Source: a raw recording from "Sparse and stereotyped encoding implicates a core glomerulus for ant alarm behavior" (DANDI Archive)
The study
The authors image odour-evoked calcium responses in the antennal lobe, the brain's first smell centre, of living clonal raider ants (Ooceraea biroi). They ask how alarm pheromones are represented across glomeruli, and how alike this is between individuals.

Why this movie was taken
It is one of many recordings in which ants received an alarm pheromone, a general odorant or paraffin oil (negative control). It was not chosen for what it shows and may be uneventful. Here a transgenic worker, 98-104 days into adulthood, received 0.75% 4-methyl-3-hexanol from 2.3 to 7.3 s. Olfactory sensory neurons express GCaMP6s (brighter when calcium rises); their axons end in the glomeruli. Two-photon imaging of the right antennal lobe; up is lateral, right is anterior, but the picture may be rotated or mirrored. Left: fluorescence, dim planes brightened. Right: rise over the first two volumes, black 0% or less, white +158%; falls are not shown. Both are maximum projections of 8 of 33 planes (35-140 µm deep, 15 µm apart), so depth is lost. Sideways movement was corrected; remaining movement or depth drift can cause speckle, patches or bright edges at right. 40 frames, about 1.2 s apart, 0 to 47.18 s; 0.385 µm per pixel.

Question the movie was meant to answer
Does calcium in the sensory axons change around the odour stimulus, and if so where, when and for how long?

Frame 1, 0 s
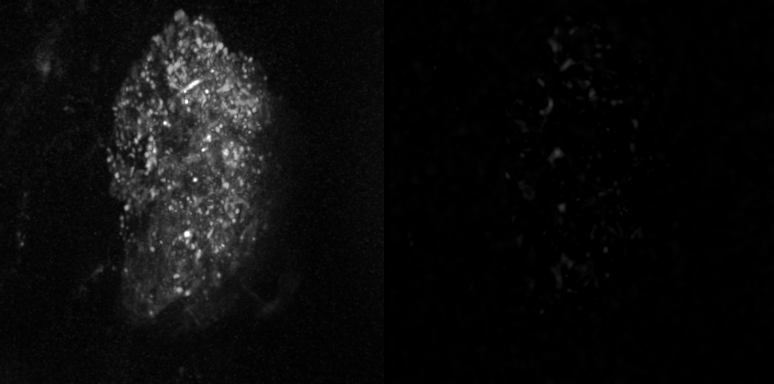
The right antennal lobe is at rest here, about two seconds before the odour arrives. Its GCaMP6s signal comes from the axons of olfactory sensory neurons, whose cell bodies lie out in the antenna. In insects, each such neuron typically expresses one odorant receptor alongside the co-receptor Orco, and axons sharing a receptor converge on the same glomerulus; this ant has roughly 500 glomeruli. When an odorant opens the receptor channels, spikes travel to the axon terminals, where calcium enters and triggers transmitter release onto projection neurons and local interneurons. GCaMP6s therefore reports the sensory input to each glomerulus, not the lobe's output.

The experiment asks which glomeruli 4-methyl-3-hexanol, an alarm pheromone, recruits, and for how long. The resting fluorescence fills an elongated lobe densely packed with labelled neuropil. Its brightest specks could be axon swellings, indicator clumps or, in an ant this old, autofluorescent pigment; brightness alone does not mean activity. The change map is nearly black, with only faint scattered flecks. Because this volume is itself half of the baseline, those flecks are small differences between the first two volumes, most likely noise, slight movement or minor spontaneous fluctuations. No glomerulus stands out as active.

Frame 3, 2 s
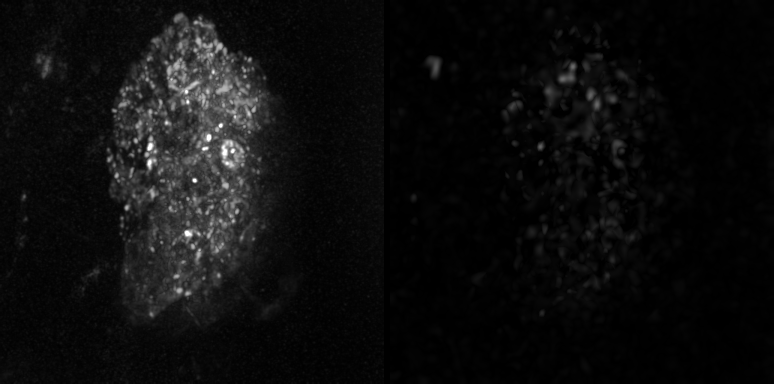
The sensory axons show no odour response yet, although this volume is the first to fall at the nominal odour onset. Faint, patchy rises now appear across much of the lobe, strongest toward its nominally lateral end, where a few points reach about 40%. One rounded structure, probably a glomerulus ringed by axon swellings and already faintly present at 0 s, becomes brighter and sharper on the nominally anterior side, yet its rise is only a weak crescent.

A depth shift of the brain explains this best: a bright streak within the lobe has faded while other specks sharpened, and a patch outside the main neuropil also rose. The resting texture had already changed between the two baseline volumes, so the brain was moving before the odour. A true calcium rise at this moment is also unlikely on timing. In other recordings from this series, including a strong response to 48% of this pheromone, the axons first brighten at about 7 to 8.5 s, so the odour probably takes several seconds to reach the antenna. An earlier study with this preparation reports a 3 s delay in its delivery system (PMC11265976).

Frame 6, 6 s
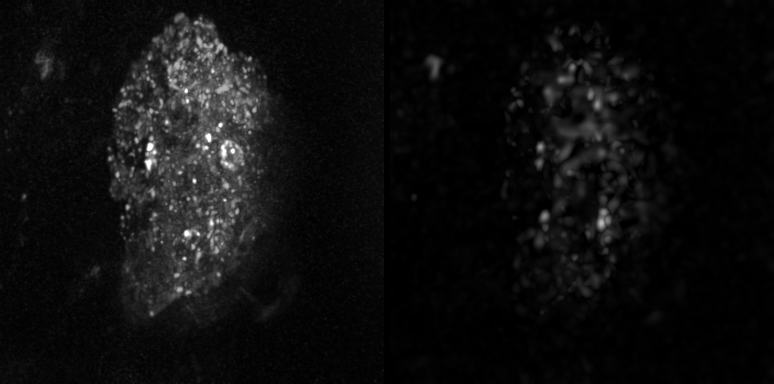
The sensory axons still show no strong, glomerulus-shaped calcium response, although two compact rises now stand out. One is a spot in the nominally medial half of the lobe, absent at 4 s, which reaches about 90% at 5 s and grows slightly by 6 s. The other is a group of probable axon swellings near the lateral end, faintly raised since 2 s, which climbs to about 65% at 5 s and slips back at 6 s. Steady receptor drive should not falter like this within one volume, so the lateral group is the weaker candidate; both also start before the odour evokes any rise in other recordings.

The rest looks like brain movement. The diffuse central rise is patchy at 4 and 5 s and returns stronger at 6 s with curved bands, whereas a glomerulus under constant odour should rise and hold or adapt smoothly. The ringed glomerulus keeps only its faint crescent, the patch outside the neuropil stays raised, and a bright central speck has dimmed, suggesting a depth shift.

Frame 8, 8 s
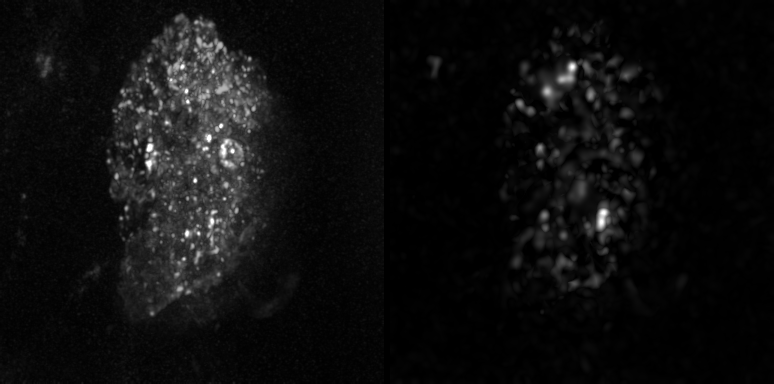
A small group of sensory axon terminals just lateral to the ringed glomerulus begins to brighten at 8 s, the first rise here with the timing of an odour response. It is an elongated structure a few micrometres wide, flat until 7 s, which now rises by about 40% and also brightens in raw fluorescence while the ring beside it stays the same. A start about six seconds after nominal onset is not too late: in other recordings with this odour delivery, clear responses also begin at 7 to 8.5 s, so the pheromone is probably only now acting on the antenna.

Two stronger rises are less easily linked to the odour. The medial spot, present since 5 s, brightens steadily from 6 to 8 s. The lateral group, already raised at 2 and 5 s, climbs again at 7 s to two or three bright points in a faint haze. Both could be calcium in axon swellings, but both began before the expected arrival, and the lateral group has already gone up and down once. Swellings drifting into a sampled plane could explain it. The diffuse central rise and the patch outside the neuropil weaken meanwhile.

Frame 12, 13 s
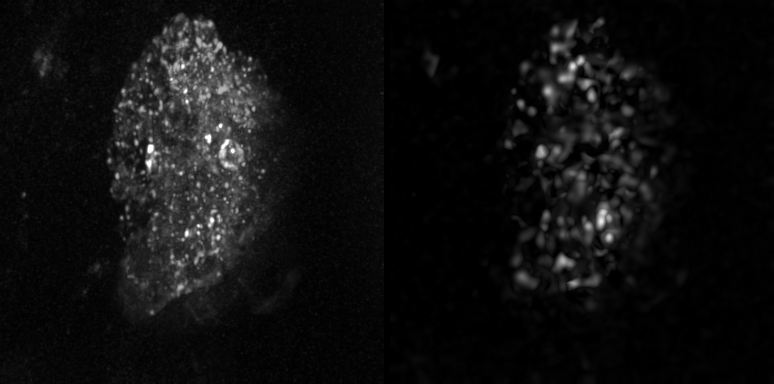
The sensory axon terminals beside the ringed glomerulus reach their peak at 10 s, about 80% above rest, and hold most of it to 13 s, as expected of an odour response. Raw fluorescence rises there too, drawing out an elongated structure, probably an axon branch or its terminals, while the neighbouring swellings keep their shape. The same structure brightened at the same times in another trial of this odour in this ant, which makes a chance depth shift unlikely. Lingering signal after the nominal pulse is normal here: clear responses in other recordings take until about 15 to 29 s to halve.

The lateral group behaves differently. It drops by about 40% between 8 and 10 s, stays low to 12 s, then partly rebrightens at 13 s without new odour. The medial spot dims at 10 s, plateaus and recovers slightly at 13 s, while a neighbouring point appears beside it. Its persistence alone does not rule out an odour response, but its start at 5 s is early.

The brain is still drifting: a diffuse central rise returns at 10 s and wanes, small rises accumulate across the lobe, and some resting specks dim while others sharpen.

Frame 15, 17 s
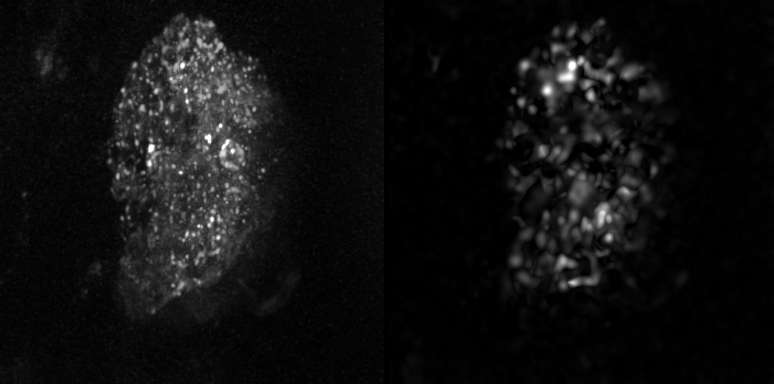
The sensory axon terminals beside the ringed glomerulus lose calcium gradually, falling from about 60% at 15 s to about 35% at 17 s, so the likely odour response is decaying. Raw fluorescence falls in step, and the decline continues whether the rest of the lobe brightens or dims.

The lateral group instead jumps. The same points lose about half their signal at 15 s, then more than recover within one volume at 16 s and hold at 17 s, almost ten seconds after nominal offset. Bursts of spontaneous firing in one glomerulus or a few neighbours could do this, but such a fast loss and return is demanding for GCaMP6s. When the lateral points fade at 15 s, the diffuse central rise and the patch outside the neuropil strengthen; when they return, both weaken. The brain is probably shifting between depths, carrying different swellings into the sampled planes.

The medial spot persists with only slight dimming by 17 s, which is compatible with a slow response but equally with a lasting change of depth. A soft, rounded rise beside it strengthens modestly, too late to link to the pheromone.

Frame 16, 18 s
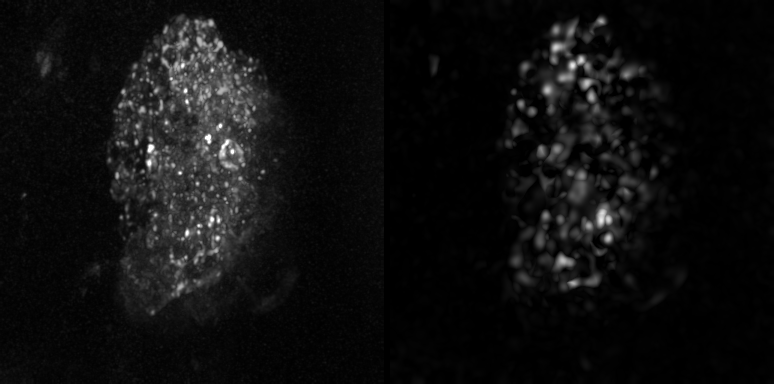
The sensory axon terminals beside the ringed glomerulus keep a weak remainder of their rise, about 30%, as the likely odour response continues to clear. The lateral group of axon swellings dims again, about eleven seconds after the nominal end of the pulse, while the medial spot brightens slightly. The lateral fall alone could be GCaMP6s decaying after a spontaneous burst. However, the three brightest points weaken together while a swelling near them and others nearer the lateral tip brighten, which fits a small depth shift carrying different swellings into the sampled planes. The patch outside the neuropil changes shape but hardly strengthens and the diffuse central rise does not grow, so the opposition between these and the lateral group is not a fixed pattern.

The medial spot's renewed brightness, without odour, weakens it as a decaying response, although sustained or spontaneous firing there cannot be excluded. The soft rounded rise beside it is little changed; its size would suit a glomerulus, but nothing ties it to the stimulus.

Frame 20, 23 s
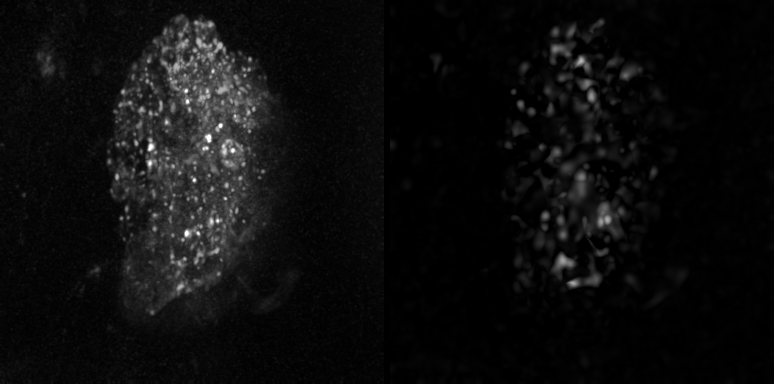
The sensory axon terminals beside the ringed glomerulus return to rest, near 20% at 19 to 21 s and below 10% by 23 s, ending a rise that lasted from 8 s to about 20 s. No other compact rise has started and cleared with that timing.

The lateral group flares again about 12 seconds after the nominal end of the pulse, more likely through drift in depth than spontaneous firing. Its three points rise together within one volume to the top of the scale at 19 s, hold at 21 s, dim at 22 s and are largely gone at 23 s. A fall over two to three seconds would suit GCaMP6s, and some neighbouring swellings barely change before 22 s. Yet by 23 s rises dim across much of the lobe, raw fluorescence dips overall, the ringed glomerulus loses its crisp outline and the point near the medial spot disappears. The lateral signal follows the fine texture of the rest of the lobe through these changes, as expected if its swellings move in and out of the sampled planes. Spontaneous firing may add to it but is not shown.

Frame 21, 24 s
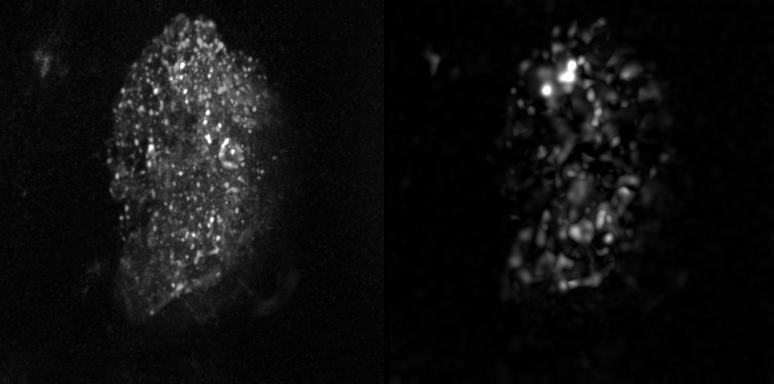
The lateral group of sensory axon swellings lights up again about 17 seconds after the nominal end of the pulse, most likely because the brain returns toward an earlier depth. Its points, almost absent at 23 s, reach the top of the scale within one volume and sit in a faint haze. Calcium rising in swellings and finer terminals of one glomerulus could look like this, and nearby swellings change far less, so some added firing is possible.

The rest of the lobe, however, changes in the same volume: the ringed glomerulus regains its crisp outline, the paired medial points give way to an elongated one, other rises appear around them, and overall brightness recovers from its dip. The 23 s loss was therefore probably a brief excursion in depth rather than a decay of calcium. The patch outside the neuropil now brightens with the lateral group instead of against it. The terminals beside the ring, which carried the likely odour response, stay at rest, so this flare is not a renewed odour response.

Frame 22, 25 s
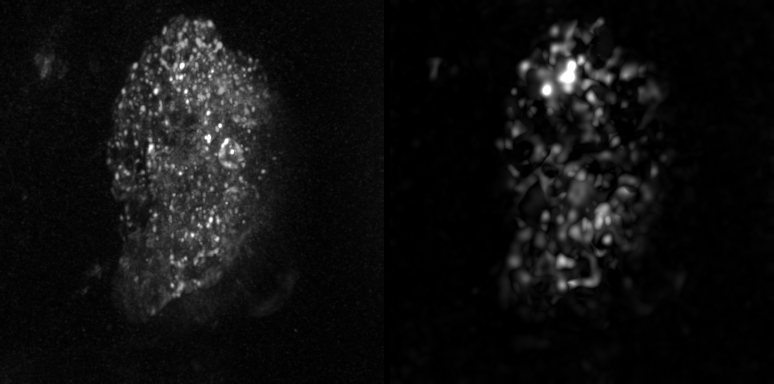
The lateral group of sensory axons stays at the top of the scale about 18 seconds after the nominal end of the pulse, while the brain holds near one of its shifted depths. The same swellings remain clipped from 24 to 25 s, and a dimmer one beside the pair brightens. Continued calcium entry could do this, and the clipped scale hides whether the peak is still rising.

Elsewhere the lobe looks shifted. Weak rises spread through its middle and nominally posterior side as a mesh around dark, rounded gaps, the medial margin gains a hooked edge, and the patch outside the neuropil dims and changes shape. Glomerular borders moving through the sampled planes would outline structures this way, whereas sensory drive should repeatedly brighten the same glomeruli. The lateral group's stability across two volumes does not prove firing, since it is brightest when the rest of the lobe shows this same shifted texture. Nothing links it to the odour.

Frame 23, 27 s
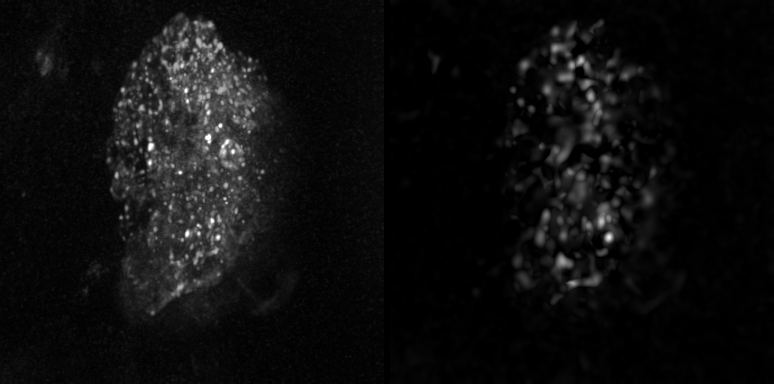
The lateral group of sensory axon swellings loses more than half of its signal within one volume, too abruptly to be calcium clearance alone. Its points were at or above the top of the scale at 25 s; now they keep about 70%, still visible in the same places. Firing may have stopped, but GCaMP6s usually takes a second or more to lose even half of a large signal, so the brain probably also shifted depth.

Other structures support this: the ringed glomerulus blurs, as it did at the 23 s dip, resting specks near the group fade, and a curved, diffuse rise strengthens in the middle of the lobe. Some neighbouring swellings barely change, so the shift may be uneven.

The point that appeared beside the original medial spot at 10 s nearly doubles, while the medial spot itself changes little. Such a jump almost 20 seconds after the nominal end of the pulse does not look like an odour response.

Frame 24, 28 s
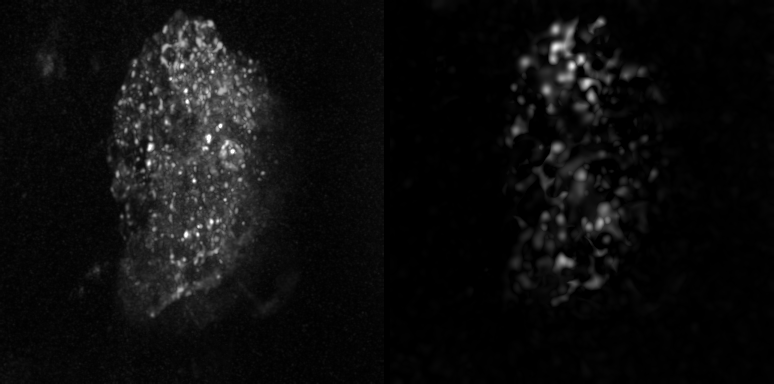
The lateral group of sensory axons recovers part of its signal about 21 seconds after the nominal end of the pulse, while the point beside the original medial spot nearly disappears. The lateral swellings return in the same places, with several neighbours and a faint haze, but stay below their 24 to 25 s peak. A new spontaneous burst could do this, but swellings moving partly back into the sampled planes fit better, because the rest of the lobe changes too.

The vanishing point falls within one volume to a small fraction of its level, although the medial spot next to it dims only modestly. That is too fast for GCaMP6s clearance alone. The soft, rounded rise nearby weakens but remains visible. The diffuse central rise weakens, the mesh around dark gaps returns, and the patch outside the neuropil vanishes, all suggesting an uneven depth shift. Neither point follows the odour.

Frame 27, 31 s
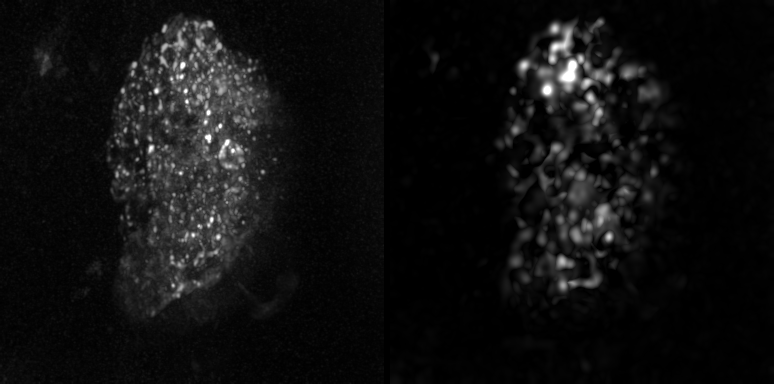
The lateral group of sensory axons flares again about 24 seconds after the nominal end of the pulse, probably because a depth shift brings its swellings back into the sampled planes. The group's points dim at 29 s and recover modestly at 30 s while the curved central band barely changes. That small step could be calcium entry, but rises elsewhere in the lobe also strengthen slightly.

The jump to the top of the scale at 31 s comes with change everywhere. The curved band, which had lasted through 30 s, breaks up, the ringed glomerulus regains its bright outline, weak rises spread to the anterior side, and the patch outside the neuropil returns. The medial margin also regains the hooked edge seen at 25 s, when the lateral group was last this bright, and the fine texture of the lobe closely resembles that volume, so the brain has probably returned to a similar depth. The terminals beside the ring show a small rise of about 25% with this shift, far below their 10 s peak.

The soft, rounded rise broadens into a glomerulus-sized disc, but too late to link to the odour.

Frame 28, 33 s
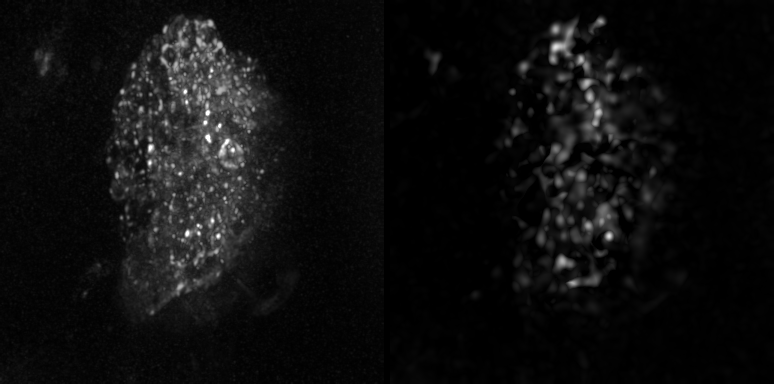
The lateral group of sensory axons loses its signal within one volume, about 25 seconds after the nominal end of the pulse, probably because the swellings shifted out of the sampled planes. Its points fall from the top of the scale to about a third, with dark gaps where the brightest pair sat and the matching specks dimmed in raw fluorescence. Calcium clearance through GCaMP6s should usually leave a larger remainder after little more than a second, so stopped firing is unlikely to explain this alone.

Rises on the anterior side and the soft disc also fade, while the diffuse central rise and the patch outside the neuropil strengthen, as in the dips at 10 and 15 s. However, the bent structure at the lateral tip, a nearby row of swellings and the point beside the medial spot barely change, so any shift is uneven.

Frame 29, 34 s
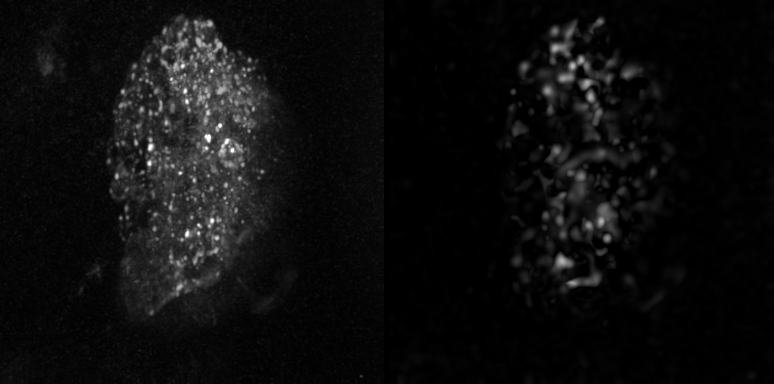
The sensory axons near the lateral tip regain only a modest signal about 27 seconds after the nominal end of the pulse, more likely because swellings are moving back into the sampled planes than because a strong burst has begun. Two or three points rise beside the dark gaps left at 33 s, and another lights up nearby, but all stay well below the 31 s flare. A weak burst of firing cannot be excluded.

The bent structure at the tip and the nearby row of swellings dim. At the same time the diffuse central rise collapses, a smooth curved band reappears across the middle of the lobe, and the patch outside the neuropil vanishes. Because that patch lies beyond the main labelled neuropil, its loss supports another uneven depth shift. The band crosses too much of the lobe to be one small glomerulus, and is probably a tissue boundary.

The original medial spot brightens while the point beside it dims by almost half. Sensory input there could be fluctuating, but opposite steps in neighbouring points fit the same uneven shift, and nothing ties them to the odour.

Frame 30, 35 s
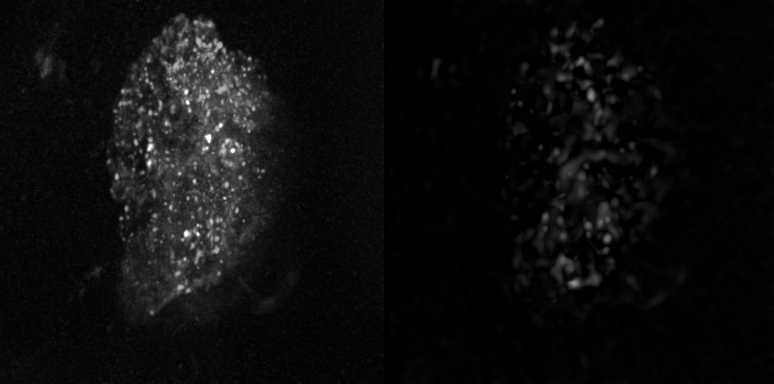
The sensory axons show weaker rises across most of the lobe about 28 seconds after the nominal end of the pulse, and the brain has probably shifted depth again rather than many glomeruli falling silent together. The modest recovery near the lateral tip is mostly lost within one volume, while one elongated swelling in the same half stays fairly bright. Meanwhile the curved band holds and broadens at its posterior end, and the patch outside the neuropil returns in both the raw fluorescence and the change map, which calcium in the lobe's terminals cannot easily explain.

The soft disc fades, and the medial spot loses half its signal in one volume, although the point beside it dims only slightly. Different axon swellings entering the sampled planes would do this better than fluctuating input to one glomerulus. A fall in spontaneous firing could contribute, but no pattern here points back to the odour.

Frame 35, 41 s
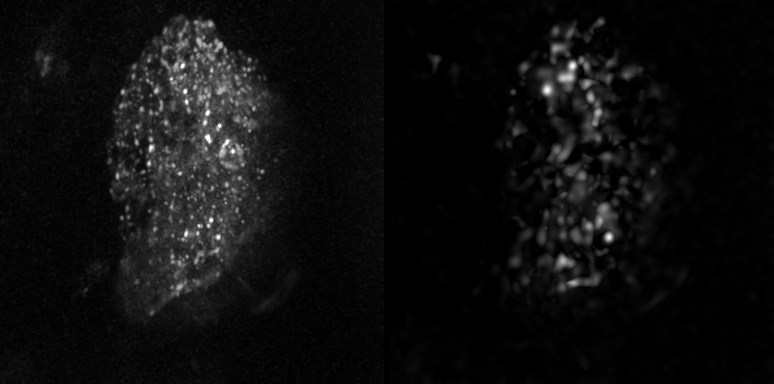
The lateral group of sensory axon swellings brightens slowly from about 29 s after the nominal end of the pulse, then jumps as the lobe shifts depth again. Two swellings and a surrounding haze rise at 36 s, strengthen by 39 s and stay raised to 40 s, while the curved central band breaks, returns, weakens and returns again. Slow calcium entry could produce this, but the texture of the rest of the lobe changes gradually in the same direction, so slow drift explains it at least as well.

At 41 s the lateral swellings, the point beside the medial spot, the soft disc and the medial margin all brighten within one volume as the band breaks up, and several bright resting specks in the medial half dim or are replaced. This moves toward the 31 s state, so the brain has probably returned to a similar depth, although a small added burst cannot be excluded. The terminals beside the ring stay close to rest, so this late flare gives no evidence of renewed odour input.

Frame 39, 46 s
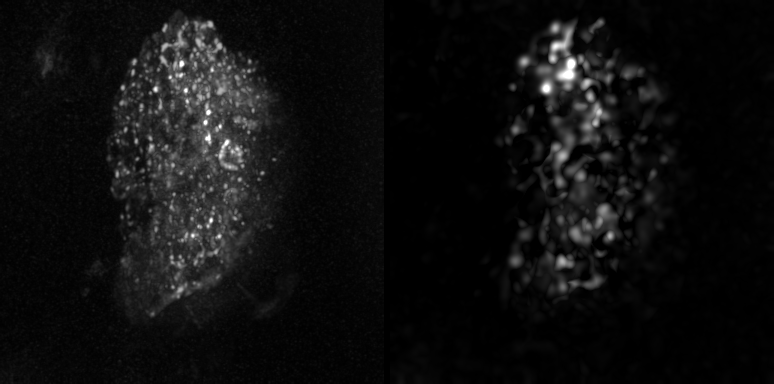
The lateral group of sensory axon swellings reaches one of its strongest signals about 39 seconds after the nominal end of the pulse, mainly because of another depth shift. The group brightens slightly from 41 to 42 s while the point beside the medial spot dims, then fades at 44 s without losing its shape. Partial calcium clearance could produce that fall, but rises weaken across the lobe in the same volume.

At 45 s rises strengthen across most of the lobe within one volume and the patch outside the neuropil nearly disappears, so movement is more likely than simultaneous firing of many receptor types. By 46 s structures at the nearby tip brighten further. The raw fluorescence shows new outlines at the tip and rearranged specks medially, so new axons are entering the sampled planes. Added firing in the lateral group cannot be excluded.

The lateral group's repeated late flares match or exceed its rise around 7 to 8 s, so it gives no convincing odour-locked response.

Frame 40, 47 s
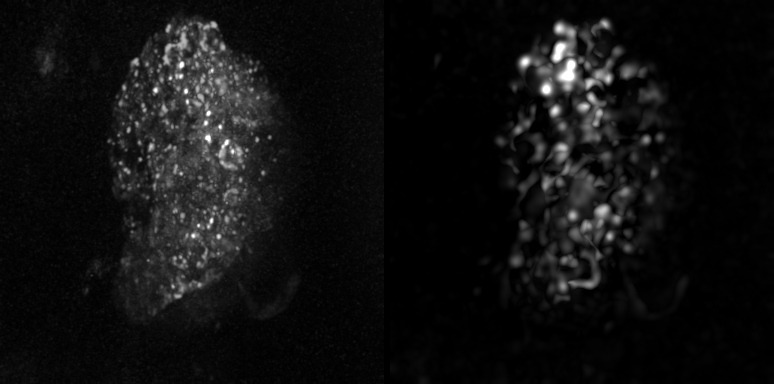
The lateral group of sensory axon swellings ends the recording with one of its strongest signals, about 40 seconds after the nominal end of the pulse, and depth movement probably accounts for most of it. The main points hold their positions and stay at the top of the scale, while swellings toward the tip and at the posterior edge brighten beside them. Local firing could contribute, but many separate swellings across the lobe also sharpen within this volume. The medial margin gains a bent edge, resting specks rearrange, and a curved structure beyond the medial-anterior neuropil becomes clearer in raw fluorescence and appears in the change map. Calcium in the lobe's terminals cannot easily explain that, so the sampled tissue has shifted again, by more than at any earlier step.

Over the whole movie, one small structure does rise and decay like an odour response: the terminals just lateral to the ringed glomerulus, which brightened from 8 s, peaked near 80% at 10 s and were back at rest by about 23 s. The lateral group and medial spot do not follow the odour. Other weak or brief responses could still be hidden by movement.

